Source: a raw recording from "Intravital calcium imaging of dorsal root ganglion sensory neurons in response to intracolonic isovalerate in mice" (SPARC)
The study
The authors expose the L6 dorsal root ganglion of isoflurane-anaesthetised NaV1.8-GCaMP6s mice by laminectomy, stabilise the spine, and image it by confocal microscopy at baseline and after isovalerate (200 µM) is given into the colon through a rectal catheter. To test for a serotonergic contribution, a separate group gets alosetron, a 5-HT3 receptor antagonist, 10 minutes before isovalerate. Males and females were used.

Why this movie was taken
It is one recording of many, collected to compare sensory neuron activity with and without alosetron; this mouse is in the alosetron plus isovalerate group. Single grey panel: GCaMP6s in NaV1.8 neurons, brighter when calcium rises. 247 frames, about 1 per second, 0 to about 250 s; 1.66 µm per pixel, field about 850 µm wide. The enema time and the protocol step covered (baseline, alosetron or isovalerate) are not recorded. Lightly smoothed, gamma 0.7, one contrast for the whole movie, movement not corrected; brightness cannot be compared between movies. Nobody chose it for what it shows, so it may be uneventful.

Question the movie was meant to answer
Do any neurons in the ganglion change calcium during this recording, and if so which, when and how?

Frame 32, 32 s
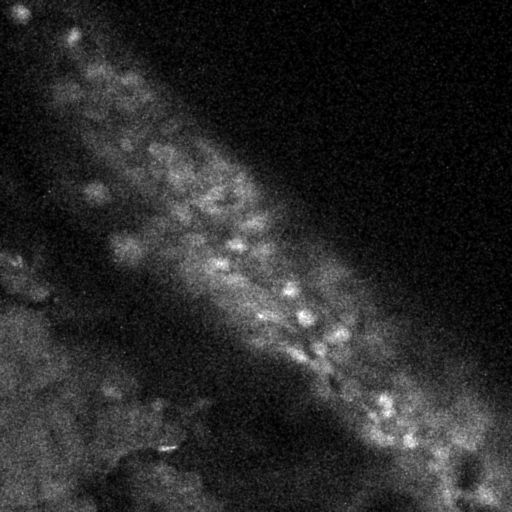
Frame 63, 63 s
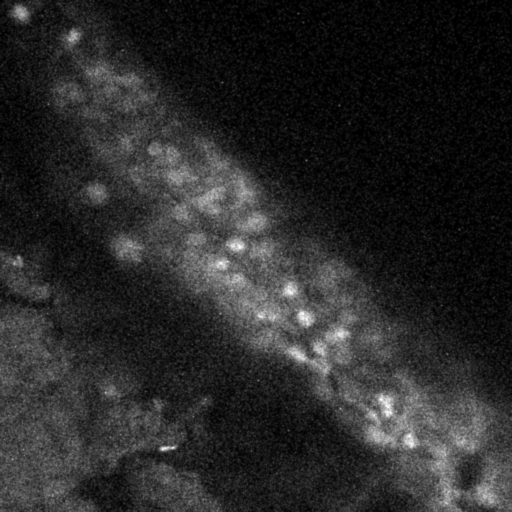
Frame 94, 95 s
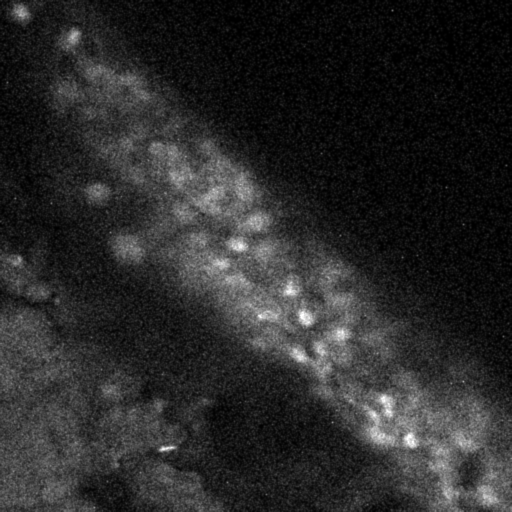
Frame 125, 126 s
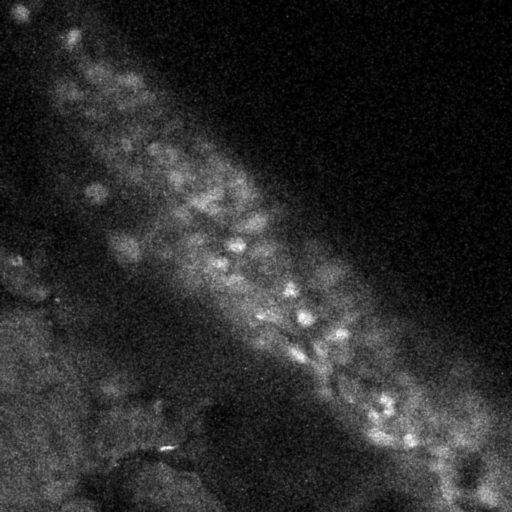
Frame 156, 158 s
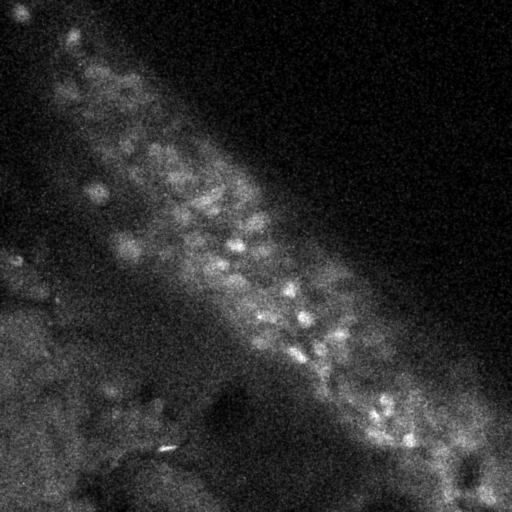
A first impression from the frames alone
Group recruitment is staggered over several seconds, as a rising drive crossing different thresholds would produce. The notes time onsets in sequence: a small mid-ganglion cell at 64 s, the active neuron near the pair at 66 s, its partner at 68 s, mid-ganglion and margin cells near 69 s, and an end-of-ganglion soma at about 71 s. The sheets show the mid-ganglion and end cells bright at 71 s but not at 63 s, while the pair and most bright somata hold. A sudden tissue shift would change all cells in the same frame. A drive that ramps up, such as organ distension or contraction, would recruit low-threshold afferents first; that is inference. The order does not run steadily along the ganglion, so a travelling wave is less likely. No stimulus time is recorded, so neither isovalerate nor failed 5-HT3 blockade can be invoked.

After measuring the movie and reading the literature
Staggered nerve-cell volley about 65 seconds in
In one recording from an anaesthetised mouse, nine sensory neurons scattered through a spinal ganglion switched on one after another within about eight seconds, at roughly the time when activity also rose in four of five other recordings; what set them off was not recorded, and the one order test possible found no fixed order.

Not tested, and deciding: what set the volley off. The record gives no enema time and no vehicle movie was available.

Seen: nine neurons start between frames 64 and 72, four strongly (40 to 215 percent), and three more at 74. The end cell near the steady pair jumps at frame 66, its partner at 68, a mid-ganglion cell at 68 and an outer-margin cell at 69. The steady pair and muscle hold. Movement is under a pixel, and averaging or excerpting cannot make lags of seconds between distant cells. The strength of the group is modest: timing beats shuffling when weak cells are included (p=0.003-0.007 in windows of 6-11 frames) but not within 3 frames (p=0.08-0.25), nor with a strict detector (p=0.65).

The time recurs. Four of five other movies have an activity peak at frames 69-100, three of them with a significant onset cluster (one from the same mouse); 11-7b has no significant cluster, and a very active female ganglion peaks near 390. Aligning all six gives a common peak (p=0.0002; one movie per mouse p=0.0008). In the second movie of this mouse the ganglion shifts about 1 µm around the volley and returns; in the main movie the shift is 0.3 µm and not distinctive. In 7-1-195 the largest motion and the largest volley do not coincide, and 11-7b shows no clear shift. An event imposed about a minute in is my best explanation (55%), with rectal delivery its simplest form (40%).

The threshold account is only partly supported. Spread onsets fit a ramp, and colorectal afferents in L6 do differ in pressure threshold (PMC6513768, a check, the nearest paper opened). But fixed thresholds predict a repeatable order. The end cell leads its partner by two frames, then rises with it at 75, just after three cells not seen earlier. In mouse 11-3c, 12 cells joined two volleys and their ranks did not agree (rho -0.39, p=0.21). This weakens the idea without refuting it, because the drives may differ. Onset did not follow position significantly in any of three movies (main by hand), with few cells. Slow GCaMP6s may hide early spikes.

Neither isovalerate nor failed 5-HT3 block can be read from this. A review reports that the related paper found responses in a few percent of neurons, attenuated by alosetron in males; the paper itself could not be opened. What remains new is small: an in vivo example of a staggered volley with a suspected timed cause. A logged vehicle infusion with colonic pressure would decide it.

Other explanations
1) Endogenous colon, bladder or body movement unrelated to delivery: about 20%. For: repeated rises, small tissue shift. Against: similar recording time in several mice.
2) Coincidence of spontaneously active cells: about 15%. For: strict detector p=0.65; single cells active throughout. Against: p=0.003-0.007 with weaker cells, cross-movie alignment.
3) Direct mechanical or vascular excitation of the ganglion (as in PMC12140901): about 7%. For: small shift near the volley. Against: cells scattered, first onset (64) before the ganglion step (71), shift 0.3 µm.
4) Motion or focus artefact: under 3%. Against: abrupt rise, slower decay, neighbours steady, sub-pixel shift.
5) Isovalerate acting chemically, despite alosetron: a version of the imposed event; not separable from fluid or handling.
6) Travelling wave: not supported but not excluded with so few cells (main about +0.36, n=9, by hand; 11-3c -0.09, n=24; 6-2-142 -0.36, n=11, p=0.28).
7) Lags from detection: GCaMP6s may hide sparse early spikes, so visible onset may lag true onset; not excluded.

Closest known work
Nearest opened: PMC6513768 (opened, passages): ex vivo GCaMP6f imaging of L5-S1 DRG during stepped colorectal distension; low- and high-threshold afferents respond at different pressures; in L6 most classes are intermingled, high-threshold muscular cells lie caudally. Same: L6, scattered responders, threshold classes. Differs: controlled pressure, ex vivo, known colorectal cells. Left as new here: only an uncontrolled in vivo example of onsets spread over about eight seconds, cause unknown.
PMC12140901 (opened, passages): clustered firing of adjacent neurons in injured ganglia, linked to vessel motion; poking a vessel evoked clusters mostly after 5-20 s. Differs: injury, adjacent cells.
PMC11017743 (opened, passages): spontaneous DRG transients in vivo in inflammation; no group timing in passages read.
PMC13257258 (opened, passages): review of Bayrer et al.; population fractions only.
PMC7991386 (opened, passages): imaging method; nothing on stagger in passages read.
PMC6824308 (opened, passages): intracolonic irritants; no in vivo DRG imaging in passages read.

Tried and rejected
Exponential-rise onset fits gave unstable errors for single-frame jumps. First chance test inflated by duplicate ROIs. Matching responders between main and Image5 failed (offsets disagree, tile correlations 0.09-0.45), so 'same cells twice' is untested. The event detector is noisy in busy movies: inverted/positive events 114/143 in 11-3c, 48/71 in 6-2-142, 265/390 in 7-1-195, so their onset counts are approximate. Order could not be tested in 6-2-142 (3 shared cells) or by the strict detector in the main movie (1 shared cell).
PROCESSING: all 247 frames of a single plane were used, with no projection or frame skipping; the z traces in a check have no temporal averaging. The supplied frames are lightly smoothed, 8-bit, gamma 0.7 (inverted approximately here), so percentages are approximate. Smoothing could blur an onset or spread one bright cell to its neighbour, but could not produce 3-frame lags between distant cells.

